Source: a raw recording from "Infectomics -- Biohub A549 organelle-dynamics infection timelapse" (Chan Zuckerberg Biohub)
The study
The archive films live A549 human lung adenocarcinoma cells carrying fluorescent organelle reporters, with and without flavivirus infection, on a combined label-free and light-sheet microscope. With this marker there are six uninfected fields (well A1) and six fields given Zika virus at MOI 5 (well A2).

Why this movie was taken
It is one uninfected control field (no virus or vehicle), not chosen for any event. Top: fluorescence, green = SEC61B (endoplasmic reticulum), magenta = mCherry viral infection sensor. From general knowledge, not the record, such sensors are anchored in the ER and move into the nucleus once the viral protease cuts them. Bottom: label-free phase of the same field, one plane. There are 66 frames, 30 min apart, from 3.5 to 36 h after the other wells were infected (taking the archive's time as the first frame); 0.186 µm per pixel. Four frames are empty and shown black. Fluorescence is a projection that may not span the whole cell depth, shown with fixed contrast and gamma 0.7; bright parts can saturate. Bleaching, drift and focus are uncorrected. Fields of one well may overlap.

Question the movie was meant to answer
Without virus, how do the cells, their ER and the sensor's distribution look and change, if at all, over this period?

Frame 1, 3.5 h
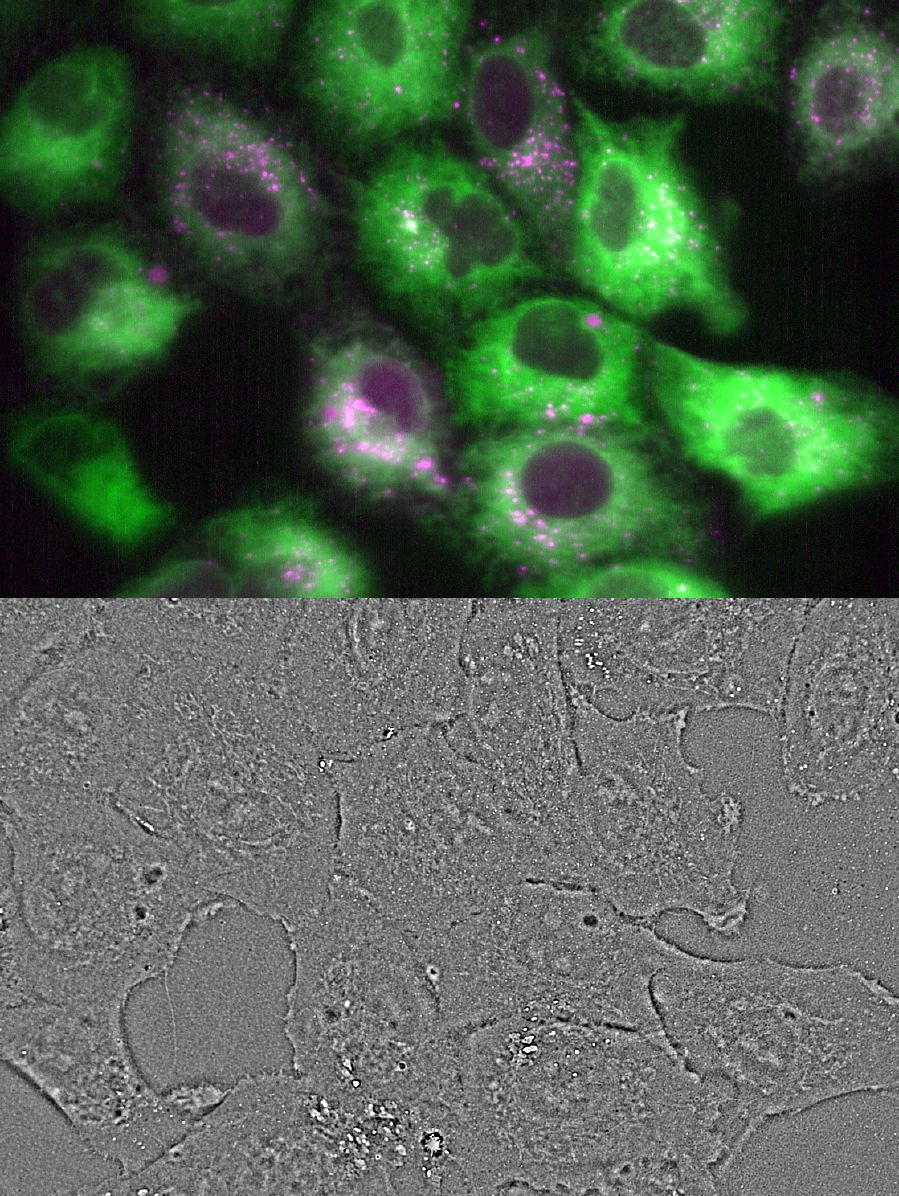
These A549 lung carcinoma cells carry two reporters of the same membrane system. SEC61B, a subunit of the translocon through which new secretory and membrane proteins enter the ER, marks a network continuous with the nuclear envelope. The mCherry sensor is, in designs of this type, tethered to the ER until a flaviviral protease cuts it and frees a fragment to enter the nucleus. With no virus here, the field tests how much ER shape and sensor location vary on their own.

The cells are spread and attached in a subconfluent sheet, with phase showing thin margins bordering open gaps. Their ER is densest beside the nucleus, where the cytoplasm is thickest, and thins into a faint mesh toward the edges. Reporter levels differ widely between neighbours, probably reflecting unequal expression; several cells with weak SEC61B show the sensor most clearly.

The sensor is not a simple ER pattern: much of it sits in perinuclear puncta, probably lysosomes, where mCherry resists degradation, or aggregates. Several nuclei also carry a faint, diffuse sensor signal, so some nuclear signal exists without infection, through leakage, background cleavage or out-of-focus light. One nucleus is deeply lobed, a common irregularity in cancer lines. No cell is visibly rounded up for mitosis.

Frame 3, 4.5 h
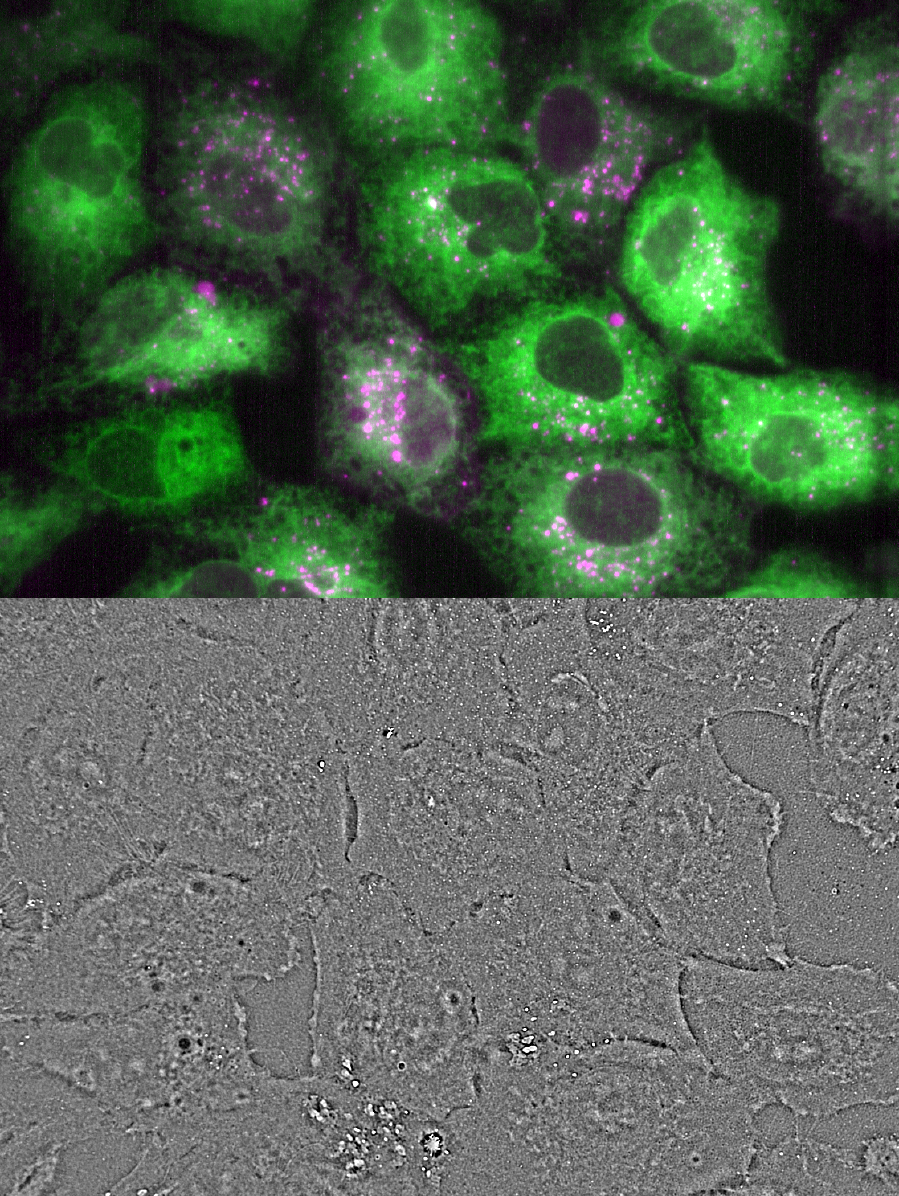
The cells are crawling into open substrate and closing the sheet while staying attached. From the side nearest the lower-left cells, the margin advances and the enclosed gap shrinks from about 25 to 12 µm wide, with more of the closure in the first half hour. Substrate debris beside them stays put, so this is migration, probably driven by actin-rich lamellipodia. Another cell draws in a rounded lobe and meets its neighbour, closing the notch between them.

The ER mesh and nuclear rims look crisper, but better focus could explain this, so it is not evidence of remodelling. The diffuse nuclear sensor signal also weakens in some cells, supporting out-of-focus light as part of its source.

The largest sensor bodies coincide with dark, round phase structures that travel with their cells, so they are physical compartments or inclusions, possibly enlarged lysosomes. A similar phase body in a lower-left cell instead leaves a hole in the ER and lacks sensor, perhaps a vacuole or lipid droplet.

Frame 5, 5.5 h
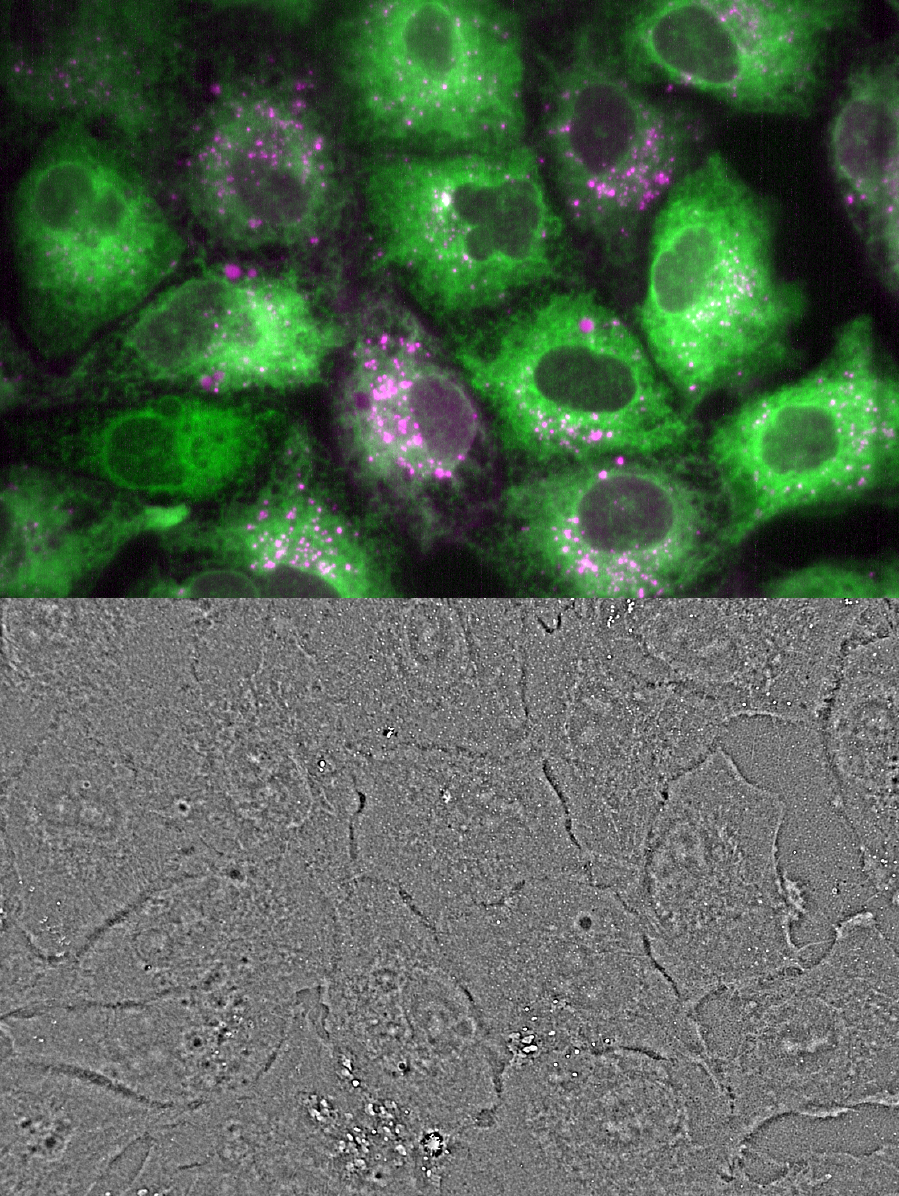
The neighbouring cells have now closed the lower-left gap, about 12 µm wide an hour ago, with ER mesh following the thin margin into the former opening. The sheet is also rearranging: the lower-right cell shifts into the remaining right-hand gap and extends a pointed, ruffled process, probably actin-driven, while its trailing side pulls back and the space behind it widens. A cell at lower left forms a short process with a SEC61B-dense tip, perhaps thick or folded cytoplasm rather than new ER synthesis.

In the central cell, the nucleus flattens from nearly round to an indented oval, so nuclear shape is dynamic here, probably under cytoskeletal load. Its large sensor body moves about 6 µm relative to the nucleus, along with its phase counterpart, supporting a mobile compartment or inclusion.

Sensor puncta regroup but stay mostly perinuclear. One sensor-rich cell's nucleus looks clearer, yet there is no general nuclear accumulation.

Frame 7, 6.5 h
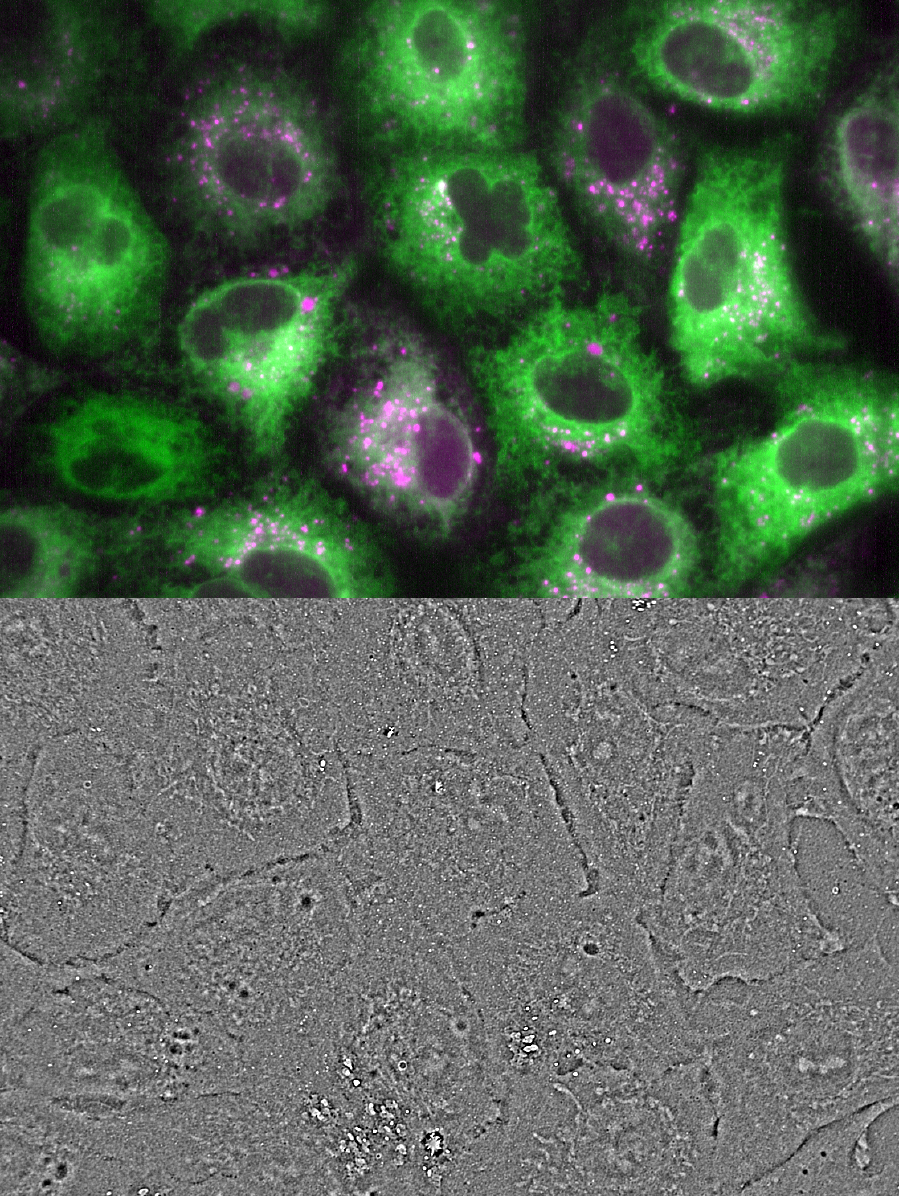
The cells keep closing the sheet by spreading and changing contacts. On the right, the SEC61B-rich cell broadens its upper margin and meets its neighbours, sealing the top of the open gap and leaving a small teardrop. The lower-right opening also nearly closes.

Others contract: the elongated cell left of centre draws into a compact wedge as its nucleus shifts roughly 10 µm, bringing the large sensor body and its phase counterpart along. The SEC61B-dense process at lower left has withdrawn, so it was transient. The central nucleus loses its indentation, showing that deformation to be reversible, probably as cytoskeletal load shifts.

In the sensor-rich cell below centre and one at upper right, the nucleus stands out more clearly in sensor, ending sharply at its rim. The nuclear sensor level itself barely changes in the first cell and rises only slightly in the second; what falls, by about half, is the SEC61B haze lying over both nuclei. The sharp edge still favours a real nuclear pool, possibly from leakage or virus-independent cleavage, but not one that is growing. Many other nuclei remain faint.

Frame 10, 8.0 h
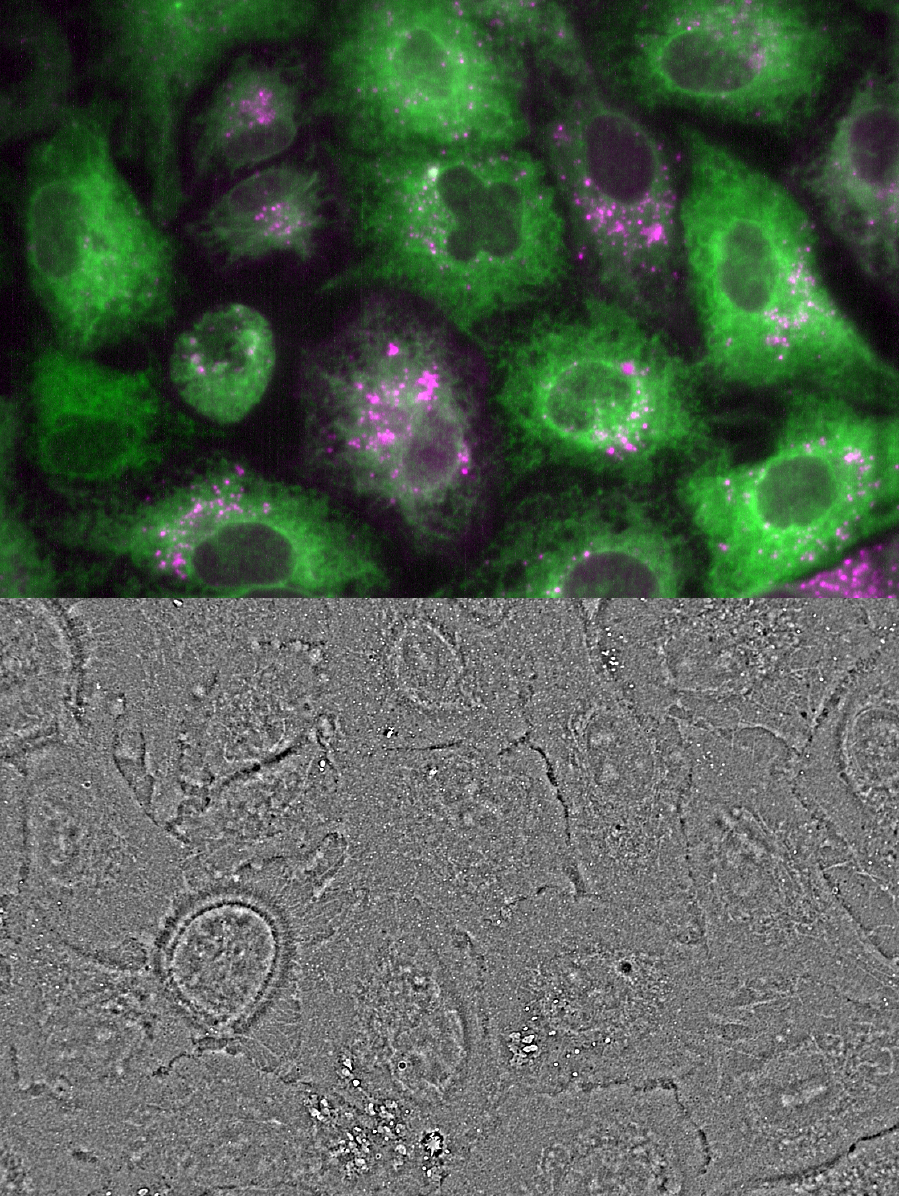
Two cells are taking the sheet from pure migration into division. The weakly SEC61B-positive cell at upper left loses its distinct nuclear outline by 7.0 h, rounds up by 7.5 h with ER and sensor puncta ringing a cleared centre (probably the spindle and chromosome region), and by 8.0 h is two flattening daughters separated by a sharp boundary. Anaphase and furrowing therefore fell within one 30 min gap. Both daughters inherit ER and sensor puncta.

The elongated cell left of centre, which had re-spread after its compact phase, rounds abruptly between 7.5 and 8.0 h. Fine radial fibres link it to the substrate, probably retraction fibres that will guide re-spreading. Mitotic entry is likely, though its outcome is not yet visible.

Nuclear envelope breakdown would let soluble sensor mix with cytoplasm, so division can shift sensor location without virus. Meanwhile, the sensor-rich cell below centre spreads and its nucleus looks duller, but the sensor there drops by less than a tenth while SEC61B haze over it doubles. The pool is therefore being veiled rather than lost, and it is not accumulating.

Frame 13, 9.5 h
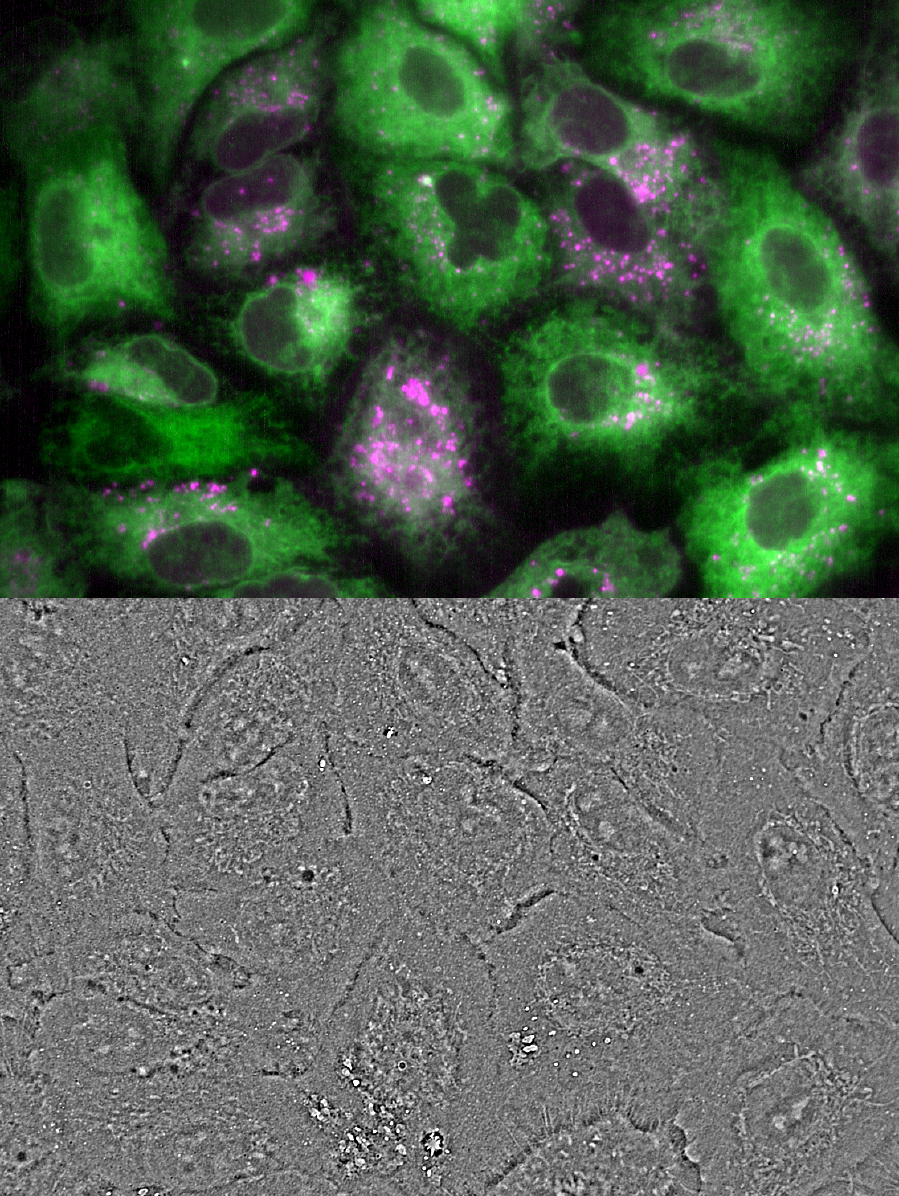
The rounded cell left of centre was indeed in mitosis: it is two apposed daughters by 8.5 h, and by 9.0 h each has a SEC61B-lined nucleus, so ER membrane has rebuilt the nuclear envelope. The daughters then part and re-spread. One remains compact with its ER heaped beside the nucleus, while its sister flattens toward the lower left. By 9.0 h the compact daughter holds a large sensor body with a dark phase counterpart, like the one the mother carried at 7.5 h, whereas the sister has only a few puncta. The inclusion probably passed whole to one side, but it is not resolved in the rounded mother at 8.0 h or the new daughters at 8.5 h, so re-formation is possible.

The earlier upper-left daughters have also regained nuclear outlines. Diffuse sensor fills both nuclei, consistent with soluble fragment being re-imported after mitosis, but the second pair shows little, so division alone does not guarantee it.

Elsewhere, a sensor-rich cell crawls down from the upper edge against its neighbour. By 9.5 h the bottom cell has pulled back its upper margin, leaving radial fibres, probably retraction fibres; this could be simple retraction or early mitotic rounding.

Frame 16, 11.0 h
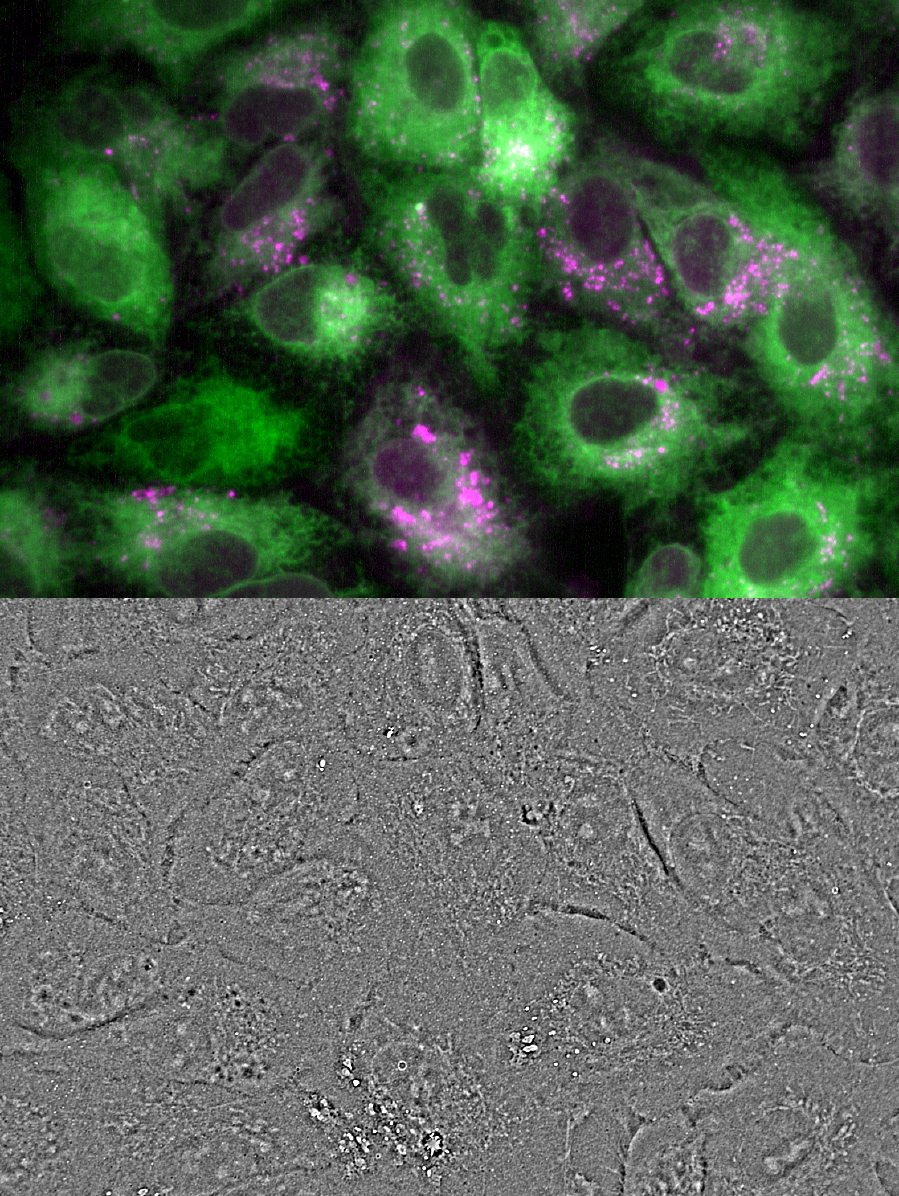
The bottom cell was rounding for mitosis, not simply retracting. By 10.0 h it has become two compact, blebbing bodies, typical of late cytokinesis, when cortical tension is uneven. The one still in view has a SEC61B-lined nucleus by 10.5 h, so ER has again rewrapped the chromatin quickly.

Migration continues. In the paired sensor-rich cells, the upper one slips past its nearly stationary neighbour, carrying its nucleus about 32 µm toward the right-hand cell and slowing as the two overlap. A SEC61B-rich cell squeezes in from the top edge, its densest ER and puncta ahead of the nucleus. The lobed nucleus narrows into two elongated lobes as its cell stretches.

In the sensor-rich cell below centre, puncta move off the nucleus and its outline becomes distinct in sensor again. The nuclear sensor level itself falls by about a fifth between 10.0 and 11.0 h, so the clarity comes from thinner overlying ER and fewer overlapping puncta, not from import. The compact daughter's large inclusion is no longer seen in either channel after 10.0 h; it may have left focus, dispersed or been expelled.

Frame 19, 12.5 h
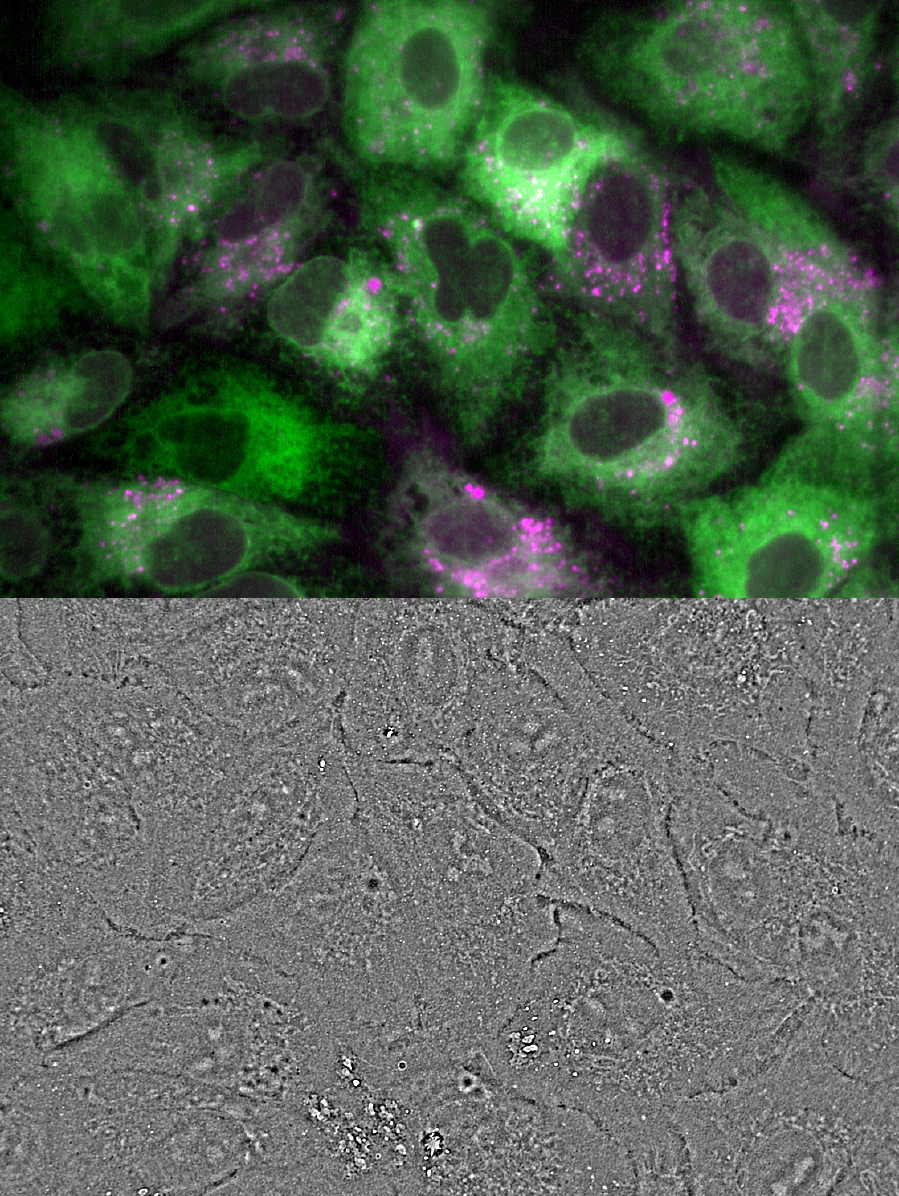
The sheet stays in a migratory phase, with no clear mitotic rounding. The SEC61B-rich cell from the top pushes its dense ER and sensor puncta between the lobed-nucleus cell and the left member of the sensor-rich pair, its nucleus following about 10 µm behind this leading mass. The lobed nucleus re-expands from narrow strips into a broad heart shape, mostly by 12.0 h, so its stretching was reversible and probably reflects changing mechanical load.

The sensor-rich cell below centre crawls toward the bottom edge, its nucleus moving about 16 µm behind its leading puncta, and draws out a thin rear whose ER contains holes, possibly vacuoles. The bottom daughter leaves view by 11.5 h.

By 12.0 h the compact daughter again shows a large sensor body with a dark phase counterpart beside its heaped ER. This is probably the inclusion lost after 10.0 h, favouring loss of focus over expulsion, though new formation remains possible. Nuclear sensor remains cell-specific, without a general rise.

